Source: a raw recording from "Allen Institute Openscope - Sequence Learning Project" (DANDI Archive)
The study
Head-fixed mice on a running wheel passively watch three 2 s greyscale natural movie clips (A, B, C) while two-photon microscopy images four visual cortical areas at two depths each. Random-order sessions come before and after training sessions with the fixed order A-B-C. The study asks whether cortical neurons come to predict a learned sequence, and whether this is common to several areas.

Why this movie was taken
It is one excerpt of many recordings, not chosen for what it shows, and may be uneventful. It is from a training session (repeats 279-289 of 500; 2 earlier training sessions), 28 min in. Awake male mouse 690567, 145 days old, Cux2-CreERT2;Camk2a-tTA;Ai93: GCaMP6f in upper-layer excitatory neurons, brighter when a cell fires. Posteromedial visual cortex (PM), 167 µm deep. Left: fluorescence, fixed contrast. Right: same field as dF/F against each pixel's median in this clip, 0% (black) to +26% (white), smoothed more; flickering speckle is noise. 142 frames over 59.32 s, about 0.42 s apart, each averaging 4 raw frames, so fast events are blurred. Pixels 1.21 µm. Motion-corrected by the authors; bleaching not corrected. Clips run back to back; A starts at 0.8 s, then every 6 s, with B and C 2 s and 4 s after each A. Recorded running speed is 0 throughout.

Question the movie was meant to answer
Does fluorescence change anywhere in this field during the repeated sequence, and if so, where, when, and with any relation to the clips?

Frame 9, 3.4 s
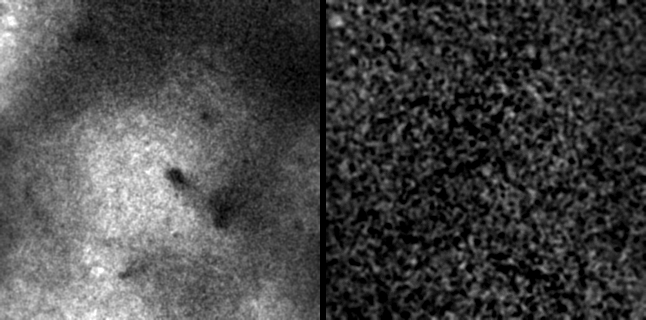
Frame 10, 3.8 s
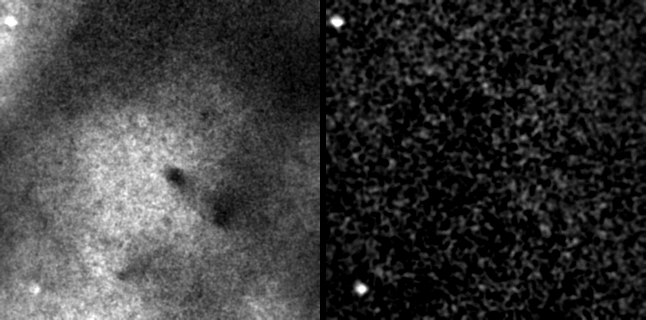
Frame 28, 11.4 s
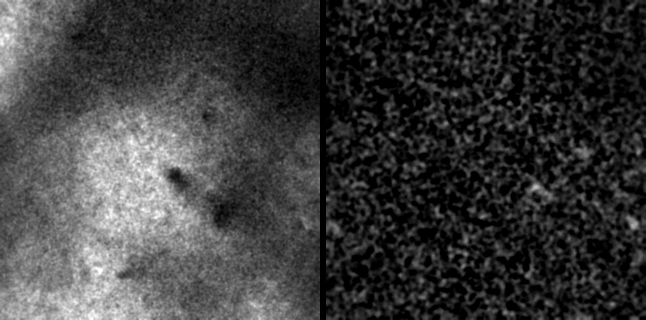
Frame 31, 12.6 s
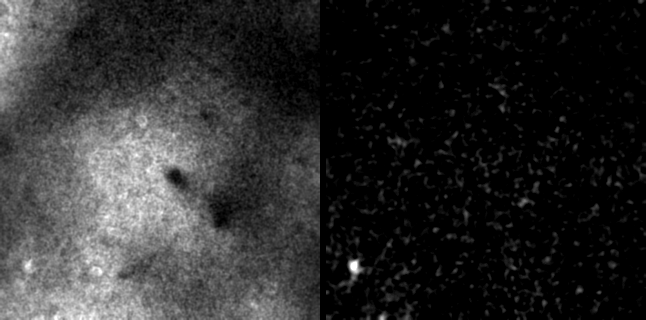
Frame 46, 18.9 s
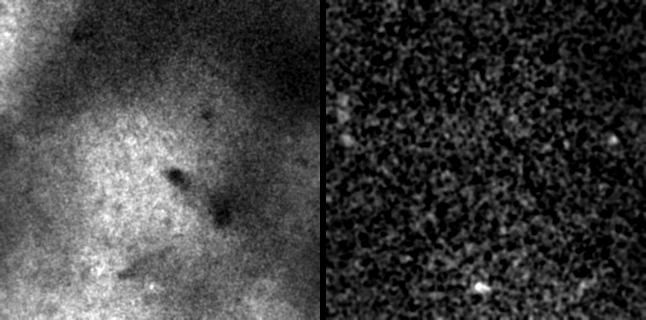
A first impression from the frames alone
The cell said to keep no clip phase may mark clip boundaries of every kind. The notes judge this neuron against the 6 s A-B-C cycle and find no phase. Against the 2 s clip grid, its strong bursts all fall near a boundary: 0.8 s (C to A), 21.0 s (0.2 s after A to B), 28.6 s (0.2 s before B to C), 48.4-48.8 s (C to A) and 50.9 s (0.1 s after A to B). A weaker ring at 24.8 s also falls on a boundary; one at 27.3 s is about 0.5 s after. It fires at all three kinds of switch, and the events at 0.4, 28.6 and 48.4 s begin before the new clip. Inference: it could signal a change of scene, or expect one every 2 s, regardless of content. That would be closer to learned timing than tuning to one clip. There are few bursts and the grid was chosen after seeing them, so chance remains possible.

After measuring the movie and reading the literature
One neuron's bursts near clip switches: probably chance
A mouse visual-cortex neuron fired a few strong bursts that seemed to cluster where one film clip replaced another, but a missed burst, wide timing scatter and its behaviour in two other sessions give no good evidence that it signals clip changes, though one minute of film cannot rule this out.

Said first: the tests this claim needs, all 500 repeats of this cell, the random block and unaveraged frames, could not be run. What could be run does not support it, and does not exclude it.

The neuron and its bursts are real. Its soma, and at 21.0 s several processes, light up far above noise at 0.4-0.8, 21.0-21.5, 28.6, 48.4-48.8 and 50.9-51.3 s, with small events at 24.8 and 27.3 s. The mouse was not running, and the surrounding tissue varied by under 6%.

Do they mark clip boundaries of every kind? First, the list omits a burst at 38.28 s (6.8 SD), half a second before a boundary and larger than either weak event listed. Second, it mixes peak and onset frames. With onsets throughout, the six larger events lag by -0.52 to +0.24 s; 5 of 6 fall within 0.45 s of a boundary, p 0.08. Vector-strength p is about 0.07-0.12, whole-trace p 0.08-0.18. Third, 24 of 30 boundaries had no nearby event. Against this, tests of distance to the boundary are mostly p 0.01-0.03 under many settings, and pooled sessions give p 0.04. These are uncorrected, and the cell and grid were chosen after looking.

Neighbours show what locking looks like: 10 of 13 active cells lock to 6 s at p<0.001, and one fires at C>A in 7 of 10 cycles. This neuron has the lowest 2 s vector strength of the 13.

Two other movies show the same field in the same mouse. The cell's five events there do not cluster at boundaries (p 0.17-0.31), though five is few and the match in the random session is poor. Three of the four day-144 events lie 0.4-0.7 s before A>B.

The best reading is sparse firing aligned by chance and selection; an unreliable response to content near the cuts is the main rival. Cause is untested: there were no eye data and no clip content. Even true clustering would not show expectation. Visual areas fire more when successive frames differ (PMC10619982), and prestimulus activity in PM occurs in naive mice (PMC13496207). Bunching near transitions after sequence training is already known for V1 populations (PMC10849505). No source paper was found.

Frame averaging cannot create the clustering, but it makes leads under 0.42 s unreadable; a 59 s excerpt with six to eight events can produce such an alignment by chance.

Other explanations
1. Unreliable visual response to content or image change near clip ends and starts (about 20%). For: visual firing is higher where successive movie frames differ more (PMC10619982); 3 of 4 day-144 events, and the 38.3 s event here, lie 0.4-0.7 s before A>B. Against: in this movie events attach to all three switches, with leads and lags, and most repeats fail. Clip content was not available to test it.

2. Eye-movement or arousal-related firing, possibly clustered at scene changes (about 7%). For: saccade-responsive cells, including in the same Cux2;Ai93 line, exist across visual areas (PMC10506534). Against: nothing specific; no eye data, so untested. Running is 0 throughout, so locomotion does not explain the bursts.

3. Content-independent boundary signal or learned 2 s expectation (about 7%). For: nominal boundary-distance p values, two pre-boundary onsets, all three switch types. Against: missed burst, jitter, 24 of 30 boundaries without an event, no held-out support. In the fixed order, clip timing and clip identity cannot be fully separated.

4. Imaging artefact (<1%). Against: soma-shaped signal with dendrites, decay over 1-3 frames; the ring varied only -4.5 to +5.7%, and although it was at its maximum at 21.04 s it was within about 2% at the other bursts.

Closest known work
Nearest: PMC10849505 (passages opened): V1 L2/3 two-photon, passive ABCD gratings over days. After training more cells peak at or near element onset or immediately before the next transition. Same: fixed learned sequence, passive viewing, activity near transitions. Differs: V1, 250 ms gratings, population result over many trials. Left as new: only that 1 PM cell might mark switches between movie clips of every kind, which is not established here.

PMC13496207 (passages opened): L2/3 excitatory, VIP and SST cells in PM/V2M and PPC; prestimulus ramps occur in naive mice and are attributed to intrinsic timing, not prediction. Differs: audio-visual pulses with gaps.

PMC10619982 (passages opened): in visual areas ensemble firing is higher when frame-to-frame image correlation is lower. Differs: one continuous movie, electrophysiology.

PMC8397750 (passages opened): V1 L2/3 responses to a repeated movie are sparse episodes, stable in time but unstable in gain across weeks.

PMC10506534 (passages opened): saccade-responsive cells across mouse visual areas.

PMC12094227 (abstract only): firing between images ramps through omissions in visual cortex.

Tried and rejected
Correction to my first draft: 10, not 11, of 13 active cells lock to 6 s at p<0.001. Pooled field-wide 2 s signal: R 0.15, 0.13 and 0.03 in three movies, no strong common volley. 2 s vector strength alone as evidence of boundary coding: rejected, because a cell locked to one moment of the 6 s cycle also locks at 2 s. Period scan 1-6 s: the five strong onsets fit 2.52 s better (R 0.88) than 2 s; about 5% of periods do as well as 2 s.

Excerpting and averaging: averaging 4 raw frames blurs onsets by 0.42 s and makes lead or lag below that unreadable; it cannot create 2 s clustering, and start- or centre-stamping barely changes the tests. Taking 59 s of a 50 min block can create apparent clustering from six to eight events. Saturation hides relative burst size. Not testable: all 500 repeats, raw frames, eye tracking, clip content.

